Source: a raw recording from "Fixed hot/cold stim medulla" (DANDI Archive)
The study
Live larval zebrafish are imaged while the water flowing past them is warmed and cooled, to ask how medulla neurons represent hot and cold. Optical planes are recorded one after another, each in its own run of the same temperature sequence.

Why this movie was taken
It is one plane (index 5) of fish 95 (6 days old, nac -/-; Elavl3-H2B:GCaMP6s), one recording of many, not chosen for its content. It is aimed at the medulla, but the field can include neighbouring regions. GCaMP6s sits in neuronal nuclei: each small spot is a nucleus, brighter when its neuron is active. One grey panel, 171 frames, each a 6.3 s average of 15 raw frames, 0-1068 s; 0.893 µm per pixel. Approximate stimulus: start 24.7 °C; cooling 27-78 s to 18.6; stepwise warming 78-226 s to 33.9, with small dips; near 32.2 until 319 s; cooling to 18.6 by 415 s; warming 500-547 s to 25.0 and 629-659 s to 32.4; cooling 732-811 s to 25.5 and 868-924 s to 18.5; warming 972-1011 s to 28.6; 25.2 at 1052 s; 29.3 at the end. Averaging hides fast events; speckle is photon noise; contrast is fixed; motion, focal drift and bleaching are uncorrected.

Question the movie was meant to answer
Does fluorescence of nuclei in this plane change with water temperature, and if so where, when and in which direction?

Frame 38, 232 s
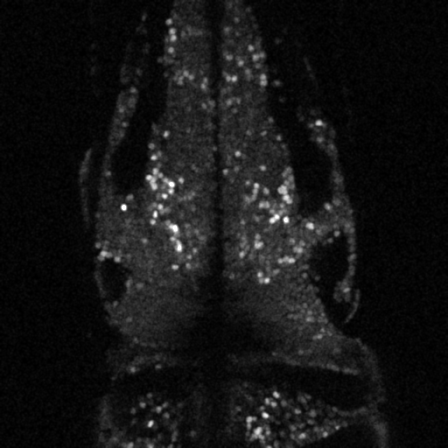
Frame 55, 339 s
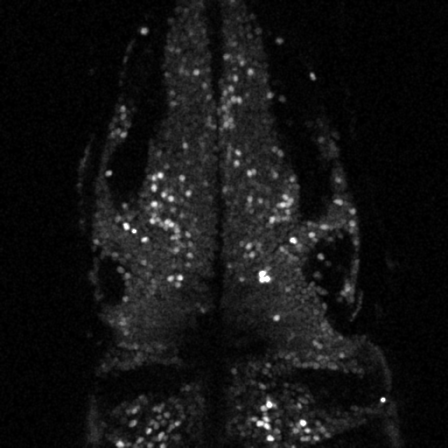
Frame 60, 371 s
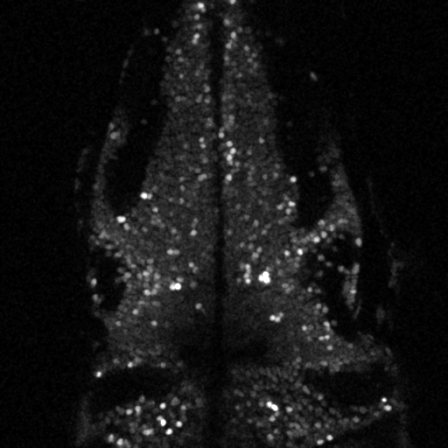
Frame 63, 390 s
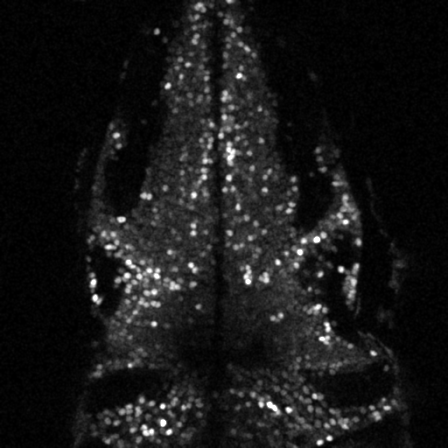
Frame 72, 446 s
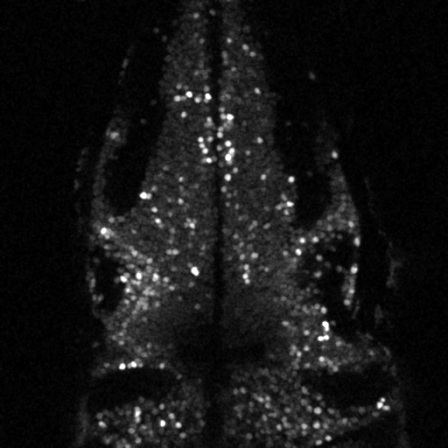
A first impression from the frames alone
Slow, bilaterally paired warm integrator that outlasts the heat. Seen: the trio is dark in matching planes before heat (157 and 628-647 s), partly lit by about 213 s, intense by 270 s, and bright again by 716 s in the second heat. It stays bright at 371 s and 823 s, in water back near 25-26 °C. A pair about equally far from the midline on the other side is bright at 339-371 and 773-823 s, so the trio is probably not a one-sided oddity. The build-up is slower than the abrupt lateral heat recruitment. Inference: these few cells may integrate or remember recent heat, since indicator kinetics alone would slow the lateral cells equally.

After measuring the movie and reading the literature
Three hindbrain cells fade slowly after heat
In one zebrafish larva, three neighbouring hindbrain neurons light up in warm water and take about half a minute to fade once it is back near 25 °C, but their slow build-up is partly focus drift and 10 of 28 other heat-responsive cells keep their signal about as well.

The claim most in need of testing, that these cells remember heat, could not be tested: there is no second fish with a matched plane, no volume-corrected trace, no varied pulse length and no tail or tissue-temperature record. What can be said concerns three cells in one fish.

All three light strongly in both long warm episodes. The tissue moves through the focal plane as the water changes temperature; two depth estimates follow the same cycle (r = 0.99). At two matched depth ranges the trio is dark in 36 non-hot frames and more than 20-fold brighter in 20 hot or just-after-hot frames. The heat response is real.

The build-up is weaker evidence. In the first episode brightness rises, dips and rises with depth; at equal depth 213 s and 263 s differ little (0.30 and 0.36). A lag survives in the second: at similar depth the trio has 12-19 % of the brightness it reaches about 45 s later, whereas three prompt cells have 77-93 %. Four other heat cells lag too.

The persistence is seen, but not unique. Between 811 and 868 s, near 25 °C and at nearly constant depth, the trio fades with time constants of 29-34 s; one reference cell fades in 16 s and another is nearly silent. This clean window exists in one of two coolings. Against specialness, 12 of 28 other heat-responsive regions keep as large a fraction of their signal as the least persistent trio cell, and 10 of 28 do after baseline subtraction. Many are weak or active at baseline, but at least one is a clean slow heat cell. Twelve of 29 other well-fitted cells have time constants of 30 s or more. The trio also shows small prompt or cold blips near 170, 490 and 1005 s.

A static threshold fails because the trio is silent at 25 °C, and at 28-29.5 °C, on the way up. A leaky filter of warmth fits better, but that describes the fluorescence. Slow calcium clearance in these very bright cells remains a serious rival. The mirror pair fades similarly, but enters focus only as cooling begins, and one member fires in the cold; homology is untested.

Averaging cannot create a 30 s fade; uncorrected motion does create much of the build-up. None of five other movies gave a matched plane. The record reports no results. The nearest opened paper already mentions temperature-integrating neurons and slow thermal receptive fields. What is left as new is the location and possible pairing, in one fish.

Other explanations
1. Purely focus, about 3 %. For: depth cycles with temperature and shapes the build-up. Against: trio dark in 36 depth-matched non-hot frames; fade at near-constant depth.

2. Slow calcium clearance or indicator saturation in very bright cells, about 25 %. For: the trio are the brightest heat cells; the indicator is a slow nuclear one. Against: in 32 well-fitted heat cells peak does not predict tau (Spearman 0.08, p 0.65); bright c7 has tau about 5 s, though c7 is out of focus during the fade. Not excluded.

3. Static warmth threshold near 25 °C, about 3 %. Against: silent at 547-629 s at 25.1 °C and at 640-647 s at 28.0-29.5 °C, at a depth where the cells are later bright.

4. Tissue temperature lagging the thermometer as the whole cause, about 4 %. Against: 3 prompt risers and 2 prompt faders (c5, c9) in the same field. No tissue thermometer.

5. Slow response to behaviour or arousal during heat: not separable; no tail data. Included in the main explanation.

6. The mirror pair responds to cooling from heat rather than matching the trio: open, because it enters focus as cooling begins.

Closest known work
Nearest opened: PMC10310322 (Costabile et al. 2023, eLife; passages).
Same: larval zebrafish, temperature stimuli, slow nuclear indicator. It says earlier work found neurons 'whose activity is consistent with integration of temperature fluctuations' (citing Haesemeyer 2019), reports slow-timescale heating and cooling receptive fields (forebrain) that may exceed its 10 s history window, fast heating-rate cells almost exclusively in hindbrain, and medial rhombomere 1-2 neurons carrying little behavioural information.
Differs / left as new: the passages do not describe a small, possibly paired, rostral hindbrain group fading over about 30 s after heat. Here that rests on three cells in one fish.

PMC12151342 (Anderson et al. 2025; passages opened). Same: thermosensory larvae. Differs: behaviour and mixed-selectivity models, no such cells.

PMC4244806 (passages opened): nuclear GCaMP3, t1/2 off about 2 s in cultured cells; H2B kinetics not then characterised. Different indicator.

PMC5985529 (Haesemeyer 2018), PMC10849091 (Palieri 2024), PMC4669073 (Haesemeyer 2015): tried, not in the open collection. Memory only: the 2018 paper describes fast and slow hindbrain heat-ON types; if so, the slow type would cover much of this.

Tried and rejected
- Focus as the whole cause: rejected by depth-matched frames, but it explains much of the reported build-up.
- Uniqueness of the trio: not upheld (12 of 28 other ROIs persist as well raw, 10 of 28 after baseline subtraction; 12 of 29 others with tau of 30 s or more). Single ROIs in this table can still be affected by depth.
- Static threshold: rejected.
- Brightness predicting slow decay: no correlation.
- Separate rise constant: hit its limit, unusable.
- Slow-heat-cell scan in five other movies: few good fits, contaminated by drift and brightness changes; the one large gain over a static fit (fish 90, x 160, y 204) is a moving tissue edge.
- Could processing have made it? No projection was used and the 6.3 s averaging cannot create a 30 s fade. Missing motion correction does create much of the build-up. Display clipping flattens the trio's peak (30-39 frames, masked) but not the fade after about 816 s. Gamma was undone; the depth proxies include some active pixels.

